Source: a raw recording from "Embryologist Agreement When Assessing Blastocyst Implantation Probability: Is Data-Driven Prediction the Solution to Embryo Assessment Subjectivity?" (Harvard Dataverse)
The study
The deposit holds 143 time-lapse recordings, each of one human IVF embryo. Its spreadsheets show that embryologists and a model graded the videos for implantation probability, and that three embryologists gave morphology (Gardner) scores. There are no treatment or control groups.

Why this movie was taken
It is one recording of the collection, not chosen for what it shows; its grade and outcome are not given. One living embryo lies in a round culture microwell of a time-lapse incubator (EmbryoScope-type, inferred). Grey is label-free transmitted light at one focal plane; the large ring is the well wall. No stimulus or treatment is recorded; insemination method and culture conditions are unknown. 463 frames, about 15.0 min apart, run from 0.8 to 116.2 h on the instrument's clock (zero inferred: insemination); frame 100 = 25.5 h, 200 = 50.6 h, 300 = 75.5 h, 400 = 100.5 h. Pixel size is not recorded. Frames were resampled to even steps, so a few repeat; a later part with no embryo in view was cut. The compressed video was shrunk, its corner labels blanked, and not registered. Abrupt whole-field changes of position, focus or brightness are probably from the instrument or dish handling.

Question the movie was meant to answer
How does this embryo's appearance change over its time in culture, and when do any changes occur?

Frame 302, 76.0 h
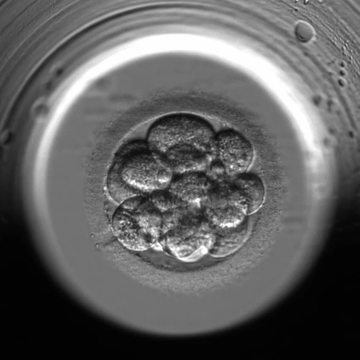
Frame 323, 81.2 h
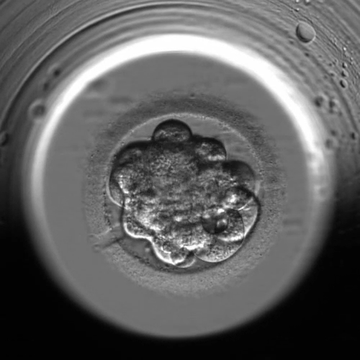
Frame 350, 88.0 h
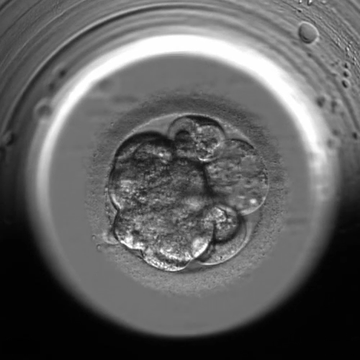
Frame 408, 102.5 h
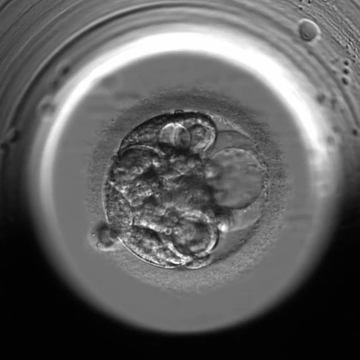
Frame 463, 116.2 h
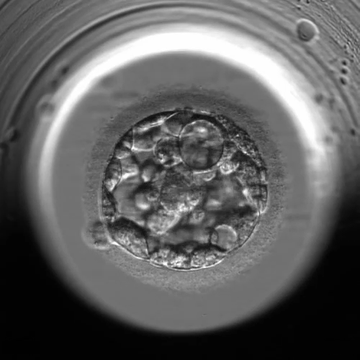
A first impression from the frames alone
Vacuole-bearing cells left out of compaction appear to rejoin the embryo and spread as outer cells. Seen: a granular upper cell carrying clear spheres stands apart at about 95-96 h, spreads over the mass from about 97.7 h, and by 102.5-103 h forms a stretched outer crescent that still holds the spheres. A sphere like that of the lower-right excluded cell overlaps the mass by 100 h, and a similar sphere lies in the wall region at 112.7 and 116.2 h. Established: excluded cells sampled from other human blastocysts had lost many chromosomes (PMC5575028), so exclusion is often read as removal of abnormal cells. Inference: exclusion may be reversible here, so abnormal-looking cells could enter the trophectoderm, and adhesion or polarity may recover late. Simple overlap in depth is the main alternative.

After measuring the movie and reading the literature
Bubble-bearing cell outside embryo ends in wall
In one human IVF embryo, a large clear bubble that sat outside the compacted ball of cells on day four was followed into the wall of the blastocyst on day five, so at least one of its left-out cells probably rejoined.

What could not be tested comes first. There is one focal plane and no membrane, lineage or chromosome marker, so true contact, trophectoderm identity and ploidy are untested. The image is a flat view in which overlap in depth can imitate entry, and the resized, compressed video blurs fine membranes.

At compaction this embryo left several cells outside its main mass. I followed three vacuolated ones: one was traced to the blastocyst wall, one merged with the mass and was then lost, one degenerated outside.

The lower-right body carries the case. From about 86 h it is round and notched against the mass, and at 94-97.5 h it is a clear sphere with a granular cap outside the outline. Between 98 and 99.5 h the mass edge crosses it; by 101.5-104 h a smooth outer membrane runs around it. A step-limited circle track follows it from frame 386 to 457 while it shrinks. An earlier tracker failed, backward as well as forward, and contrast is poor at 424-431, so a replaced sphere is not excluded. In the expanded blastocyst it is in focus at the inner side of a wedge-shaped wall cell. At frame 458 the blastocyst collapses, a gap opens under the zona, and the sphere moves about 21 px inward with the wall. That speaks against overlap, and against a body trapped between wall and zona, which the first reader named as refuting.

The upper cell's granular part merges into an outer crescent with a sphere at about 100-104 h, but the sphere is lost at 420-436. The giant right cell never returned; it turned ghost-like and was flattened.

The likeliest account is late recompaction of one excluded cell (about 55%). An always-attached cell whose vacuole moved inward, a replaced sphere, or engulfment of a vacuolated body by a wall cell share most of the rest.

Of three other recordings, none has a vacuole-marked case. LPGR_486 shows a plain cell outside a compact mass at about 91-97 h and one common outline by about 101-103 h; the other two show no lasting excluded cell.

Re-entry of loose blastomeres is known as recompaction, seen in 39 of 83 embryos with excluded cells, and vacuoles have served as landmarks at compaction. Published schemes treat excluded cells as staying out. What remains new is one excluded, vacuole-marked body followed into the blastocyst wall. The source paper could not be opened. It is a single case of a known kind, not evidence about how often exclusion is reversed.

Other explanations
For the lower-right cell; with 55% for the main account these sum to 100%.
1. Never truly excluded (15%): an always-attached outer cell whose vacuole bulged outward, then shifted inward. For: granular cap touches the mass at 374-388. Against: round body with notches for about 12 h.
2. Engulfment of an excluded cell or vacuolated fragment by a wall cell (10%). For: the sphere lies in a wedge of denser cytoplasm and shrinks from about 21 to 12 px radius; phagocytosis by blastocyst cells is reported in mouse (PMC8085119, abstract only). Against: no disintegration seen; vacuole emptying would also shrink it.
3. Identity error: a new vacuole or small lumen replaces the old sphere at 424-431 (15%; about 40% for the upper sphere). For: poor contrast, failed backward track. Against: position and size match on both sides.
4. Overlap in depth only (5%). For: it explains frames 390-394. Against: in-focus wall position and movement with the wall at collapse.
5. Instrument jump: rejected.

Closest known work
Nearest: PMC9883889 (opened), 281 human morulae in time lapse. Recompaction is defined as reintegration of blastomeres into the morula: 168 of 281 (59.8%), including 39 of 83 (47%) embryos with excluded cells. Same: loose blastomeres go back in. Differs: excluded cells are defined as staying out for the duration of development. Left as new: one landmark-followed excluded body ending in the blastocyst wall.
PMC9627164 (opened): vacuoles as landmarks at compaction; vacuolated cells took part in 120 embryos and did not, or were extruded, in 480; mosaicism higher when they took part. No out-then-in class in the passages read.
PMC10772106 (opened at passages): excluded versus extruded classes; no re-inclusion in the passages found.
PMC5575028 (opened at passages): excluded cells with genome loss that were not incorporated and remained on the blastocyst surface; the opposite fate.
PMC7571684 (opened at passages): refractile bodies as natural landmarks traced to ICM or trophectoderm; same method, ordinary cells.
PMC8085119 (abstract only): mouse blastocyst cells clear apoptotic neighbours; relevant to rival 2.

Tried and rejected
- Greedy circle tracker: wandered at 390-405, backward run failed; replaced by dynamic programming with overlay check.
- Rim-to-outermost-edge distance as an outside/inside index: not valid before 434; used only for the collapse.
- Tracing the upper sphere to the top spheres at 437-463: identity lost at 420-436.
- Whole-field jump or repeated frames as cause: rejected.
- Searches for re-entry of excluded cells found no paper describing it.

